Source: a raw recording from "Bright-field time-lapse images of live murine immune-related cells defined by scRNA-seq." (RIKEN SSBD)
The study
The depositors filmed single live mouse cells, then isolated each with an automated cell picker and profiled it by single-cell RNA sequencing, which gave its type. One set covers three cell lines (T cell, leukemia, hematopoietic progenitor), the other primary blood CD4+ T, CD8+ T and B cells.

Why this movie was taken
It is one of many recordings in a collection pairing label-free images with sequencing-defined cell types; it was not chosen for a particular event. It shows one cell typed as the hematopoietic progenitor line, imaged in a mixture of the three lines (inferred from the file name). Single panel, greyscale bright field, one focal plane, Nikon Ti2-E, 20x objective. Brightness is optical contrast and depends on focus; there is no reporter. 30 frames, 1 min apart, 0 to 29 min. The field is 32 x 32 µm, enlarged 4x (0.08 µm per pixel as shown; original 0.32 µm), with fixed contrast and no averaging. The crop appears re-centred on the cell in each frame (inferred), so travel cannot be measured. No treatment, stimulus or control is recorded; medium, temperature and substrate are unknown.

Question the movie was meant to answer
The record states none for this file; what can be seen of this cell's outline, size and internal texture over 29 min, and does any of it change?

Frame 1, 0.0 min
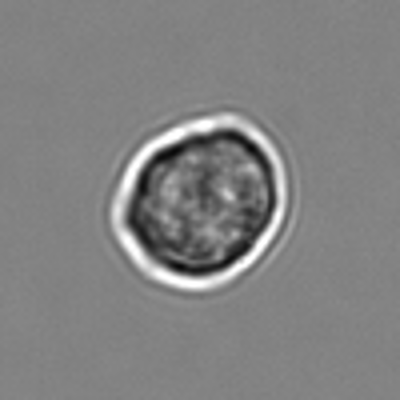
This is a single mouse hematopoietic progenitor, a cell-line relative of the bone marrow cells that divide and give rise to blood lineages. Cells of this kind generally grow in suspension, with a large nucleus filling much of the cell, a thin layer of cytoplasm carrying mitochondria and vesicles, and an actin-myosin cortex beneath the membrane. Cortical tension pulls such a cell toward a sphere, while local actin assembly or weakening of the cortex lets the surface bulge or flatten. With no stimulus recorded, the movie samples the cell's spontaneous shape and internal movement over 29 min, before sequencing gives its identity.

At the start the cell is intact and compact, about 12 to 13 µm across, with a continuous, sharply refracting margin that argues against lysis. It is not a perfect sphere: two blunt corners on roughly opposite sides and a flattened, slightly dented stretch between them suggest uneven cortical tension or weak protrusive activity, though one frame cannot separate these. It extends no lamellipodium, uropod or discrete bleb. The interior is finely mottled, probably organelles overlying an uneven nucleus; without a stain, no nuclear boundary can be assigned. I see no cleavage furrow and no large vacuole.

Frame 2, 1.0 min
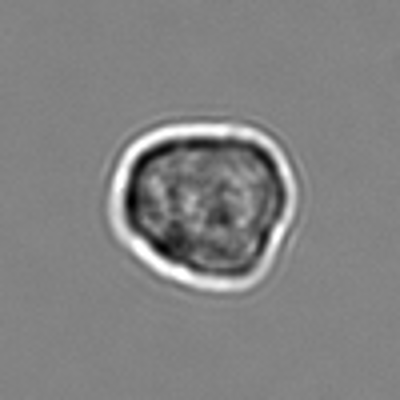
The progenitor is actively reshaping rather than sitting as a passive sphere. Within a minute the former dented flank has become a smooth, broad arc, while the opposite side now carries a blunt lobe set off by a flattened stretch on one flank and a shallow indentation on the other. Actomyosin probably tightens the cortex at those flanks while cytoplasm is pushed into the softer stretch between them, although local actin assembly could also drive the lobe outward. The cell is about 12 to 14 µm across with an unbroken margin, and its footprint is roughly 7% larger than a minute ago. A cell that flattens slightly would show this, so it need not mean swelling.

The cell may also have turned: a rotation could carry the old flat side to a new position, but turning in the plane would not by itself create the second indentation. The internal mottling is rearranged too, consistent with organelle movement, rolling or a slight focus shift. The lobe is broad, unlike a typical spherical bleb, and the indentations are too shallow and off-centre to suggest a cleavage furrow.

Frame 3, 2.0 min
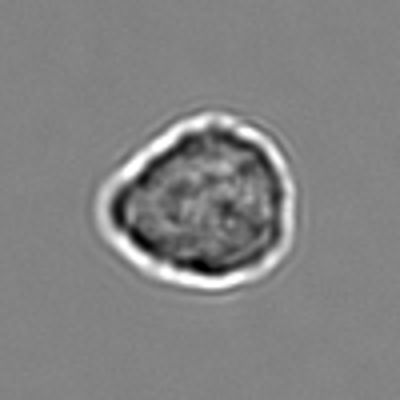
The progenitor has turned by about 30° in the plane, so much of its new outline is the old one in a new position. The mottling well inside the margin and the outline, taken separately, each match the previous minute best after a turn of this size in the same sense. The long slope, the small peak at its end and the flank with a dark spot beneath it are therefore mostly the old arc, its shoulder and the flattened stretch beside the lobe, carried round. Weak attachment and fluid movement could let a suspended cell turn like this, or its own surface activity could drive it.

Some true reshaping remains. One shoulder has been drawn out into a blunt, broad corner, lengthening the cell by about 1 µm, while the old lobe has become blunter and the dent beside it has filled out. The cortex probably relaxed at the new corner and tightened near the lobe; local actin assembly could give the same outline. The footprint is now about 12% larger than at the start, but without the cell's height no volume change can be inferred. The taper is not yet evidence of stable migratory polarity.

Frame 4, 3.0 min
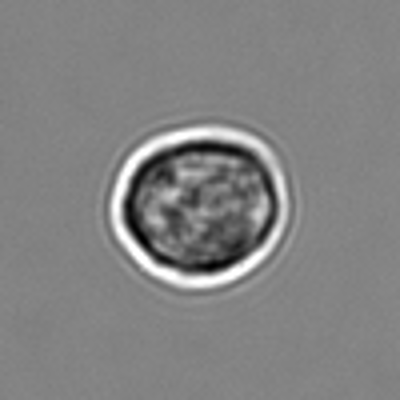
The progenitor has pulled in its protrusions and rounded up, so the tapered corner was short-lived and did not become a stable migratory front. Within a minute the corner has retracted, the notched peak has disappeared and the flattened slope between them now bows outward, leaving a smooth, slightly elongated oval with only faint straight stretches. Cortical actomyosin tension has probably become more even around the cell, returning cytoplasm from the corner to the body.

The outline is shorter by about 1.5 µm along its long axis and narrower by about 1 µm, which brings the footprint back to its starting value. A cell that rounds up can grow taller as its footprint shrinks, so this need not mean lost volume. The more even refracting margin fits a rounder, steeper-sided cell, though a focus change could contribute to it and to the apparent size.

The internal mottling is coarser and can no longer be matched, even allowing for a turn like that of the previous minute, so organelle movement and an out-of-plane roll both remain possible. I see no furrow or sign of lysis, and rounding alone does not indicate mitosis.

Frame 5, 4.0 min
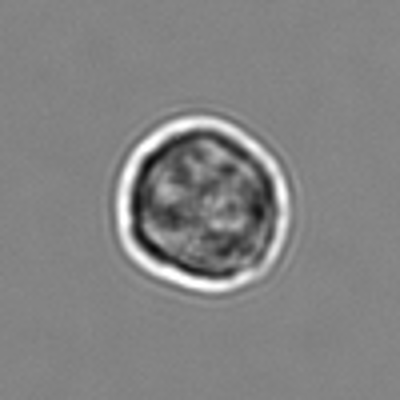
The progenitor did not stay evenly rounded: within a minute it has exchanged its oval shape for a nearly equal-sided but angular one. It has gained about 1 µm across its former short axis and lost roughly half that along the long one. The footprint rose by about 7%, so cytoplasm was probably redistributed with slight flattening. A blunt new apex bounded by straighter flanks, and a shallow dent on the far side, suggest that cortical tension has again become uneven, although local actin assembly could also push out the apex.

Near that dent, a short stretch of cortex beyond a small notch now bows slightly outward, with a fainter dark inner margin. This could be a low, thin-edged bulge, but local tilt or focus could weaken the edge too. It is not a distinct bleb.

A pale patch and the dark patch beside it appear to keep their places, which weakly favours local organelle movement and deformation over a large roll. The rest of the interior is rearranged too thoroughly to settle it.

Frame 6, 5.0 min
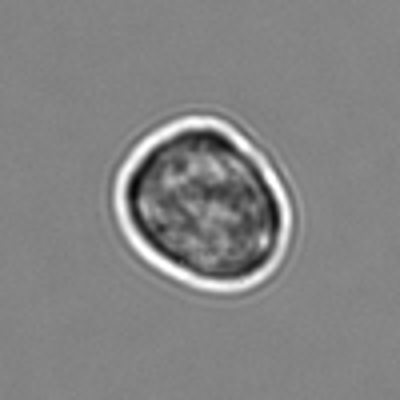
The progenitor has narrowed across one axis and become a blunt oval, losing roughly 1 µm between its two long flanks while lengthening slightly along them. The apex that appeared a minute ago persists, but the flank beside it has changed from gently convex to straight with a shallow dent, and the opposite flank has flattened. Cortical actomyosin has probably tightened along both sides, pushing cytoplasm toward the ends, although a tilt or roll of an uneven cell could give a similar outline.

The thin-edged bulge and its notch have disappeared into a smooth, rounded end with a strong dark inner margin. If it was a real bulge, the cortex there has been reinforced or pulled back within a minute.

Just inside that end, a small bright body is newly visible, perhaps a vesicle or lipid droplet that moved there or came into focus. The pale and dark patches can no longer be matched, so my case against rolling does not extend to this interval.

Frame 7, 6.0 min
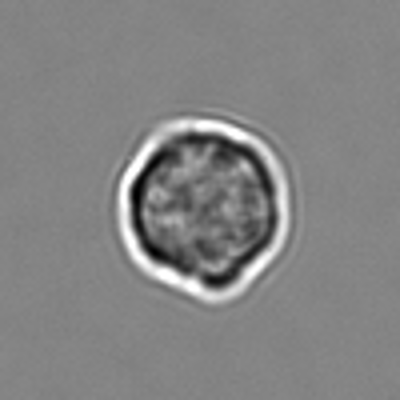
The progenitor has gathered in its long ends and pushed out a narrower protrusion, the most localized so far. It has shortened by roughly 1 µm along its former long axis and widened by a similar amount across it. The dented flank beside the old apex now bows outward, so the cortex there has probably relaxed or been pushed out by cytoplasm returning from the ends.

Near the previously smooth, rounded end, a blunt knob about 2 to 3 µm wide projects between a small notch and a newly straightened flank. Pressure driving cytoplasm through a locally weakened cortex would make such a bleb-like bulge; local actin assembly could also do so. The knob's dark interior, bounded by a pale crescent, may be organelle-poor cytoplasm, but strong edge curvature could darken it too.

The bright body cannot be matched and the mottling is rearranged, so rolling remains possible. The single, one-sided notch does not indicate a cleavage furrow.

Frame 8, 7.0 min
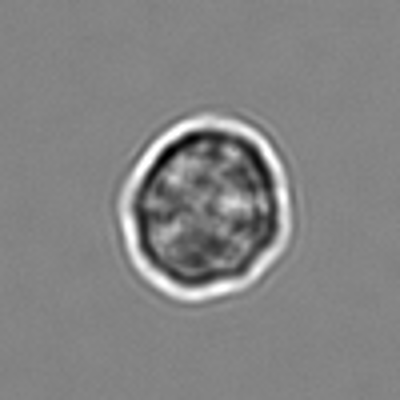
The progenitor has taken back its knob within a minute and bulged at a neighbouring stretch of cortex. A shallow dent now lies where the knob stood, while the adjacent notched flank has filled out into a broad, rounded end. In other cells, blebs expand for 10 to 30 s and are then retracted over 1 to 2 min as a rebuilt actin cortex contracts beneath the membrane (PMC4632591). That fits here, with displaced cytoplasm probably pushing out the softer stretch next door.

The interior gives a useful landmark this time: its mottling carries over well if the cell has turned by about 15°, and the turn runs away from the new rounded end. The knob therefore did not simply ride round to become that end, which now lies about 4 to 5 µm along the edge from where the turn would have carried the knob, and a large out-of-plane roll is unlikely. The turn does not exclude a bulge sliding within the membrane.

Beyond the dent the cell has formed a blunt corner, and its far flank has straightened into a long slope, yet its overall dimensions barely differ, which suggests redistribution rather than swelling. The mottling is more contrasted, with a pale patch near one flank, perhaps from a small focus change. The old notch did not deepen, further weakening a furrow interpretation.

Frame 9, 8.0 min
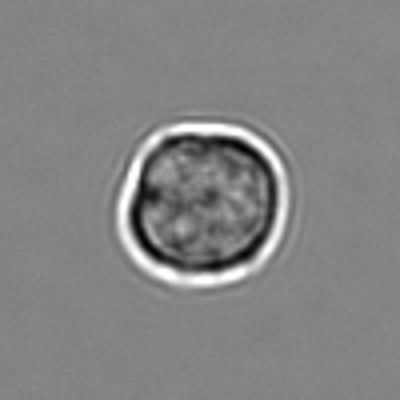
The progenitor has rounded up again, as it did at 3 min, so its spontaneous activity alternates between uneven bulging and more uniform tension. Within a minute it has shortened by about 1.5 µm along its former long axis with almost no change in width. The broad end is drawn in, and the dent and blunt corner beside it have merged into one smooth arc. Cortical actomyosin has probably tightened there and returned cytoplasm to the body. The smaller footprint need not mean lost volume, since the cell may have grown taller; a roll that turned its long axis toward the viewer would look similar.

Rounding is incomplete: one end has flattened, and the formerly sloping flank now carries a shallow dent with a dark spot just inside it, perhaps inward-bent cortex or an organelle pressed against it. The interior mottling is fainter and the dark inner margin stronger around most of the cell, which fits a rounder cell but also a focus shift. The dent is one-sided, so it is not evidence of a cleavage furrow.

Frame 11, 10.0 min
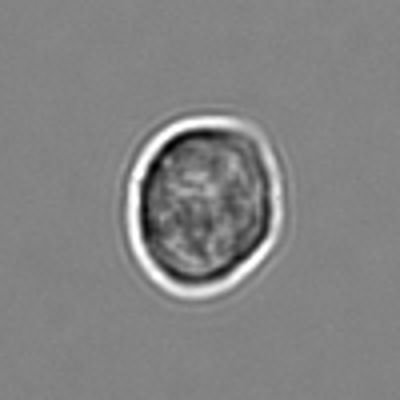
The progenitor left its rounded state by extruding its most bleb-like bulge so far, then reabsorbed it within a minute. At 9 min a knob roughly 3 µm wide stood out beside the old dent, pinched between two notches, with a dark interior like the knob at 6 min. The dark spot inside the dent kept its place at the knob's edge, suggesting inward-bent, contracted cortex beside a weaker stretch. It argues only weakly against a roll, because the rest of the mottling cannot be matched. Pressure probably drove cytoplasm through that stretch, although local actin assembly remains possible.

By 10 min the knob is gone, leaving a nearly smooth arc. In other cells, a rebuilt actin cortex retracts a bleb over about 1 to 2 min (PMC4632591), so this loss is at the quick end of that range. The cell is now an oval over 1 µm longer across its former long axis and about 1 µm narrower along it. A blunt corner with a fainter margin may be low, newly bulging cortex, or just tilt. The dent opposite the knob flattened rather than deepened, so the pair was not a furrow.

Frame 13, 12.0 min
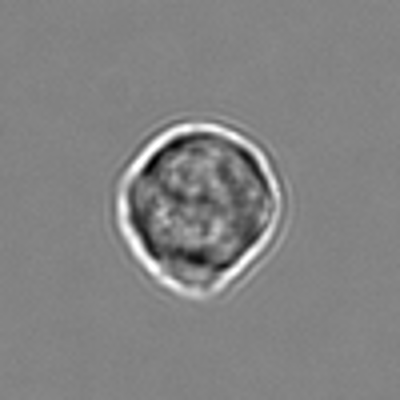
The progenitor has pushed out a cap of clear-looking cytoplasm, the strongest sign so far that it blebs. At 11 min the faint-edged corner had flattened into a straight flank, and a similar weak edge had appeared farther around. By 12 min the end beyond it carries a smooth, pale cap about 4 µm wide and 2 µm deep, set off from the mottled body by a dark band. Membrane has probably lifted from the cortex and filled with cytosol, leaving organelles behind; the band may be the old cortex or a steep body edge. An actin-driven protrusion or an overlapping fold could look similar.

The weak edge may have travelled around the cell, as circling blebs do in some other cells, or separate sites may have softened in turn. A central bright bar held its place until 11 min, arguing against a large turn up to then. The cell is now diamond-shaped with little change in overall dimensions. No paired indentation accompanies the band, so it does not indicate cytokinesis.

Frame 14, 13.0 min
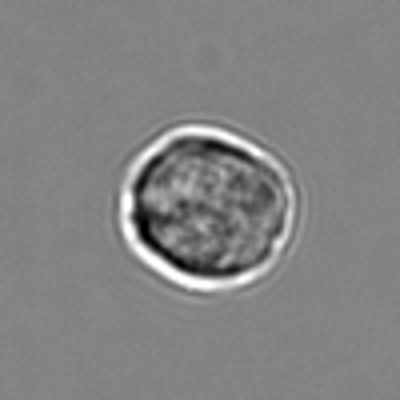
The progenitor has reabsorbed its clear cap within a minute and let a neighbouring stretch of cortex bulge instead. The capped end is now a smooth arc with a strong, continuous dark inner margin, and the dark band that set off the cap is gone. Such rapid loss fits a bleb pulled back as actin and myosin rebuilt beneath its membrane, although a retracting actin-driven protrusion or a roll could look the same.

The faint-edged corner seen at 12 min on an adjacent flank has broadened into a low bulge about 7 µm wide, bounded by a small notch on the side toward the former cap. A thin pale line inside its margin may be the old cortex or an organelle boundary, but edge optics could produce it too. This bulge was already weak-edged before the cap disappeared, which favours separate soft sites over one travelling bleb.

The cell shortened by nearly 1 µm along the cap axis and widened similarly across it, suggesting that cytoplasm was redistributed. The rearranged mottling leaves rolling possible.

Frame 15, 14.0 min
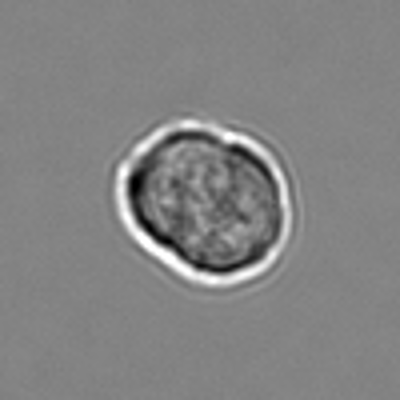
The progenitor has firmed up its low bulge and moved the unevenness of its cortex elsewhere. Within a minute the dark inner margin has returned along much of that flank, the thin pale line inside it is gone, and the small notch at its end has smoothed out. The outline was only slightly drawn in, so actin and myosin probably rebuilt beneath the bulge without much retraction, although a tilt could also sharpen the edge.

A new notch now separates this flank from a low, rounded lobe next door, and a shallow dent has formed on the nearly opposite side. This is the closest approach yet to a paired indentation, so an early furrow is worth checking. For now, localized cortical contraction beside softer stretches is the likelier explanation, because both indentations are shallow and earlier ones vanished within minutes. Overall dimensions barely changed. The mottling is finer and cannot be matched, so rolling could have brought these features into profile.

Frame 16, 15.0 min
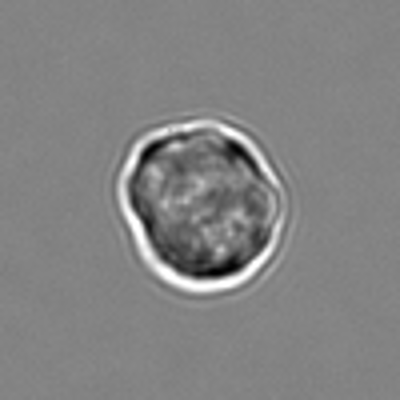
The progenitor has undone the paired indentation within a minute, so the possible furrow I raised at 14 min did not develop. The cortex at the notch has filled out into a nearly straight flank with a strong dark inner margin, while the opposite dent survives only as a shallow hollow displaced along its side. A division furrow would be expected to persist and deepen at both sites; transient local contraction fits better.

As the waist was lost, the cell became rounder, widening by about 1 µm across it and shortening from side to side by a little less, probably as cytoplasm spread back into the relaxed stretch. A new weak-edged corner about 4 µm wide now projects beyond the straightened flank, with a pale crescent just inside a faint rim. This may be membrane starting to lift from a softened cortex, although a thin actin-filled edge or local tilt could look similar. The mottling is coarser and cannot be matched, so rolling may have contributed.

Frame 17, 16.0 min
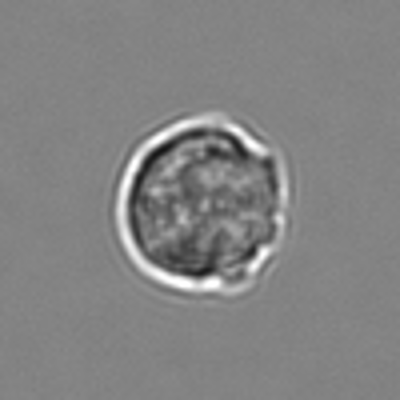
The progenitor has turned its faint-edged corner into a broad bulge and opened a second, smaller one beside it, so blebbing now clusters on one side. The corner seen at 15 min has spread from about 4 to roughly 6 or 7 µm wide, with a thin margin between two notches. A weak edge came before the bulge in roughly the same place, as at 12 to 13 min, which would fit local cortical softening. The margin on this side has been fainter than on the other for several minutes, however, so a lasting tilt or a lower edge there would give the same order of events. Mottling reaches into this bulge, so organelles may have entered it, unlike the clear cap at 12 min.

Past one notch, a short, sharply edged straight stretch separates it from a knob about 2 to 3 µm wide. That stretch is probably cortex still under tension between two weakened sites.

The opposite hollow has filled into a smooth arc with a continuous dark margin. Contraction there could have helped push cytoplasm across, though a roll could also expose these features. The cell's narrow axis has widened by nearly 1 µm and its footprint by about 5%, most simply by the outgrowth of the bulges. The notches bound a bulge rather than forming a furrow.

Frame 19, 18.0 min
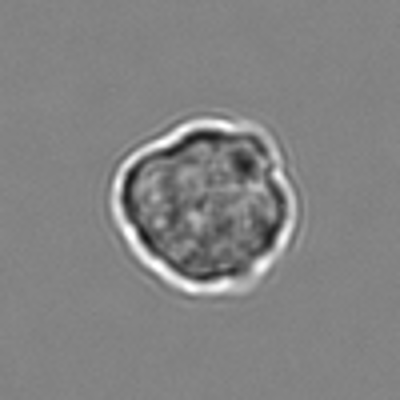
The progenitor has switched its blebbing from one side to the other and back within two minutes, so no flank stays a lasting front. By 17 min, the broad bulge and small knob had been absorbed into a smooth, dark-margined arc. The opposite flank then carried a thin-edged strip about 5 µm long, with a dark band set inward as in the 12 min cap, and a blunt lobe had risen at one end. Membrane probably lifted from the cortex along that strip, although a half-roll could also have carried the old bulge across.

By 18 min, that flank has firmed up, and the cell, having narrowed by about 1 µm, has widened again by nearly 2 µm. Several shallow dents now separate low lobes, suggesting patchy cortical contraction. A weak-edged corner lies near the old knob site, perhaps softened again. Beneath another lobe, a dark body about 2 µm wide could be a vacuole, an organelle or a surface fold. The scattered dents do not form a furrow.

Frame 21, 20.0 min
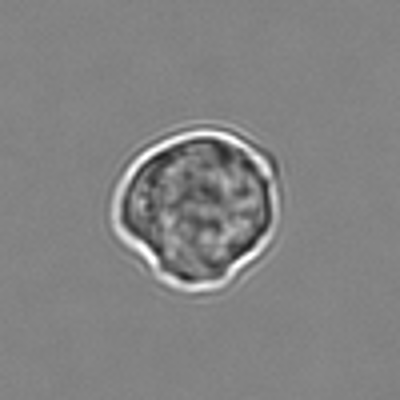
The progenitor has drawn in the weak-edged corner that formed at 19 min over the lobe holding the dark body, and set off a new lobe near the site that was faint-edged at 18 min. At 19 min that site still had a weak margin, interrupted by a small bright spot that could be a membrane fold, a tiny bleb or a vesicle. By 20 min a lobe about 6 µm wide projects there between two notches, while the opposite side has become a smooth dome with only a thin ledge at the old corner. Cortex probably contracted at the notches and across the dome, pushing cytoplasm into a less resistant stretch, though a roll could expose a lobe too. Mottling reaches inside, so organelles may have entered it.

The dark body vanished as a compact spot within a minute, making a stable vacuole less likely than a fold or moving organelle. The cell shortened by about 1.3 µm and narrowed by about 0.7 µm between 19 and 20 min, a loss of over a tenth of its footprint, perhaps because it grew taller. The paired notches flank one end rather than the middle, so they favour a lobe over a division furrow.

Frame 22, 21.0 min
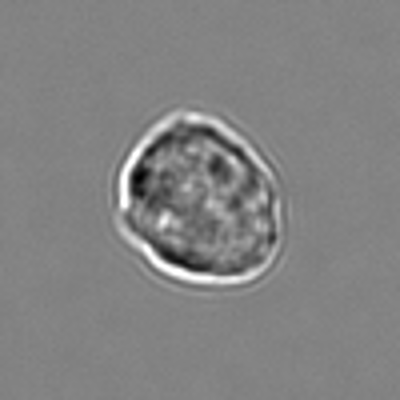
The progenitor has absorbed its lobe within a minute and pushed out a blunt apex on the opposite side. One of the notches that bounded the lobe has filled out and the other survives only as a shallow dent, leaving a smooth arc with a strong dark inner margin where the lobe stood. Actin and myosin probably rebuilt there, returning cytoplasm to the body. The dome has risen into the apex with straight flanks, lengthening the cell by about 1 µm with little change in width.

More of the margin is now faint, about a quarter of it compared with a tenth a minute ago. Beyond the remaining dent, a stretch about 4 µm long has lost its strong edge, with an abrupt break where a firm margin resumes. The opposite flank has a thin margin about 7 µm long, starting near the ledge at the old corner. These stretches may be softened cortex, or places where the edge lies lower or nearer the focal plane. The second is less telling, because it lies on the side whose margin has been the fainter for some ten minutes.

A dark patch beneath the firm flank and a bright body nearby are newly distinct, perhaps organelles or a surface fold. The rearranged mottling leaves rolling possible. Losing the paired notches further weakens a furrow interpretation.

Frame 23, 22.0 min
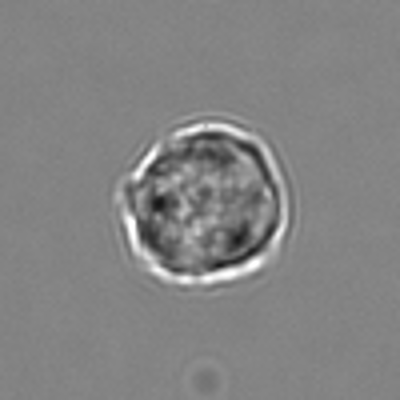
The progenitor has pulled in its apex and rounded up again, but its faint-edged margin has been rearranged rather than lost. The apex has flattened into a broad dome, shortening the cell by 1 to 2 µm along that axis and widening it by less than 0.5 µm, as cytoplasm probably spread back into the body. The long weak-edged flank has regained a strong dark inner margin without forming a distinct bulge. Actin and myosin may have tightened it, or a changed tilt may have sharpened it. Other short stretches have become faint, so between a fifth and a quarter of the margin is still weak, as a minute ago. This argues against a general firming of the cortex.

On the opposite side, the soft-looking stretch beyond the break is now firm, but a low, faint-edged bulge about 3 µm long protrudes just beside it, toward the old apex. Softening may have moved along the cortex, or the cell may have turned. The mottling as a whole cannot be matched and so cannot decide between these, although a pale streak beneath another flank seems to keep its place. A dark body about 1.5 µm wide near the bulge could be an organelle or fold.

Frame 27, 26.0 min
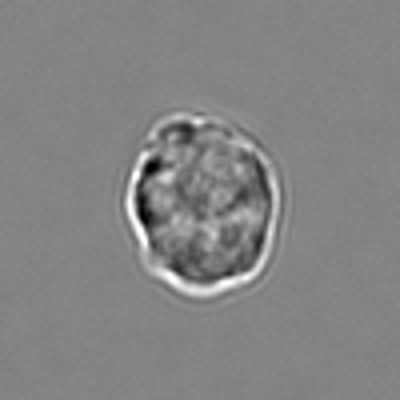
The progenitor has gone through another cycle of rounding and bulging while its refracting margin weakened sharply. At 23 min the small bulge seen at 22 min was gone, and a weak-edged corner projected from the opposite flank, beyond a notch. By 24 min the cell had absorbed the corner and rounded up, and the margin dropped to about two-thirds of its strength a minute before, becoming faint around more than half the edge. The fade has been building on one side of the cell since about 10 to 15 min, and this is its steepest step. Such a lasting, one-sided change fits a slow shift in the cell's height or tilt relative to the focal plane, or gradual flattening, at least as well as cortical loosening. At 25 min two thin-edged stretches remained on opposite sides, between firm arcs.

By 26 min the cell has lengthened by about 1.5 µm with little change in width, and its flanks have partly regained their margins, though not the strength of the first ten minutes. One end carries a thin-edged lobe about 4 µm wide, with a dark body inside and a thin-edged strip alongside; shallow dents bound the other end. The flanks have probably contracted, pushing cytoplasm toward the ends. The unbroken outline argues against lysis, and no waist has formed to suggest division.

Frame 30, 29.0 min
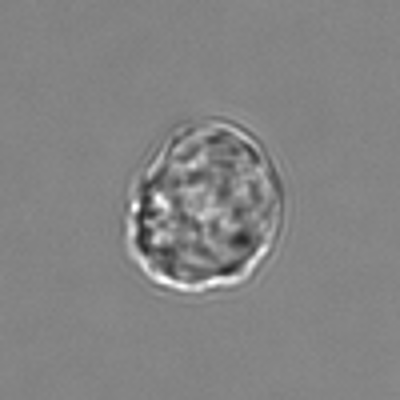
The progenitor has raised a broad end lobe and blended it into its body, the longest-lasting protrusion so far. By 27 min a thin-edged cap about 7 µm wide rose at the end that carried the small lobe at 26 min, with the crest of the outline shifted roughly 4 µm along the edge toward the thin-edged strip. The small lobe may have enlarged sideways, or the strip beside it may have bulged in turn. A dark band and pale line crossed part of the cap's base, probably old cortex beneath lifted membrane, though a fold could look similar. By 28 min mottling filled the lobe, suggesting that organelles had followed the cytosol, while a weak-edged corner appeared at the opposite end. By 29 min that corner had rounded off and the lobe had become the tapered end of an egg-shaped cell. Its crest stayed in the same place from 27 to 29 min, as expected if a new cortex had formed and held the lobe rather than pulling it back.

More than half the margin is now faint, chiefly on the side that has been fading since 10 to 15 min, so the cortex there may be soft, or the edge may lie lower or nearer focus. The cell ends intact and undivided, with a footprint about a tenth smaller than at the start, a difference that the thinner margin could itself produce. Its repeated recovery argues against lysis, but cannot exclude stress as a cause of the blebbing.

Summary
The progenitor behaves as a pressurized body held in by an actin-myosin cortex. Where the cortex probably contracts, the surface dents or straightens; where it gives way, cytoplasm bulges out until the cortex is rebuilt. These mechanisms are inferred, since nothing is labelled, and rolling or local actin assembly could explain some changes.

From 0 to 5 min the cell made blunt corners and shallow dents, turned by about 30° in the plane between 1 and 2 min, and rounded briefly at 3 min. It pushed out narrow knobs at 6 and 9 min, each gone a minute later, and rounded again at 8 min. In other cells, blebs expand in 10 to 30 s and retract over 1 to 2 min (PMC4632591), so one-minute sampling catches such bulges only once or twice. At 12 min the cell raised a pale cap that disappeared by 13 min, the clearest single sign of blebbing. From 13 to 22 min thin-edged bulges appeared on several flanks, with a many-lobed outline at 18 min. A lobe at one end at 26 min was followed by a broad cap at 27 min, which merged into an egg-shaped body by 29 min. Meanwhile the refracting margin faded, mainly on one side, from about 10 to 15 min onward, most steeply at 24 min. The cell neither divided nor visibly lysed.

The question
The movie answers this partly. The outline clearly changes, from a compact, blunt-cornered cell (0 min) to a blunt oval (5 min), a capped diamond (12 min), a lobed form (18 min) and an egg shape (29 min). The projected size mostly fluctuates by 1 to 2 µm around roughly 12 to 13 µm. The footprint is about a tenth smaller in the last six minutes than in the first six, but the margin that defines the edge thinned over the same time, so true shrinkage is not shown; volume cannot be measured in one plane. The internal mottling is rearranged from minute to minute. It can be followed with confidence across only three intervals: 1 to 2 min (a turn of about 30°), 6 to 7 min (about 15°) and 10 to 11 min (almost no turn). Elsewhere organelle movement, rolling and focus cannot be separated. No nuclear boundary can be assigned. Travel is unmeasurable because the crop appears re-centred.

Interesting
1. Faint-edged cortex tends to be cortex that already protrudes, as expected of thin or low bulges. A faint edge came before bulging in roughly the same place at 12 to 13, 15 to 16 and 18 to 20 min, but over the whole movie it did not forecast where the outline would bulge a minute later, once the existing shape was allowed for. The idea that cortical loss visibly precedes blebbing is therefore unsupported here. Image membrane and F-actin markers every few seconds, with and without myosin inhibition.

2. The 12 min cap looked clear, whereas mottling filled the end lobe by 28 min. Organelles may enter only longer-lived protrusions. Confidence is low, since mottling also reached into the bulge at 16 min, which was gone by 17 min. Track labelled mitochondria and the nucleus in three dimensions.

3. The margin lost about half its contrast between the first ten and the last six minutes, chiefly on one side. A T cell recorded from the same plate kept its margin throughout, while another progenitor's margin also faded. Flattening, a change in height or tilt relative to focus, cortical loosening and stress all remain possible; because the faint side stayed fixed while the outline changed, an optical contribution is likely. Use focus-locked z-stacks with annexin V and a viability dye, varying substrate and illumination.

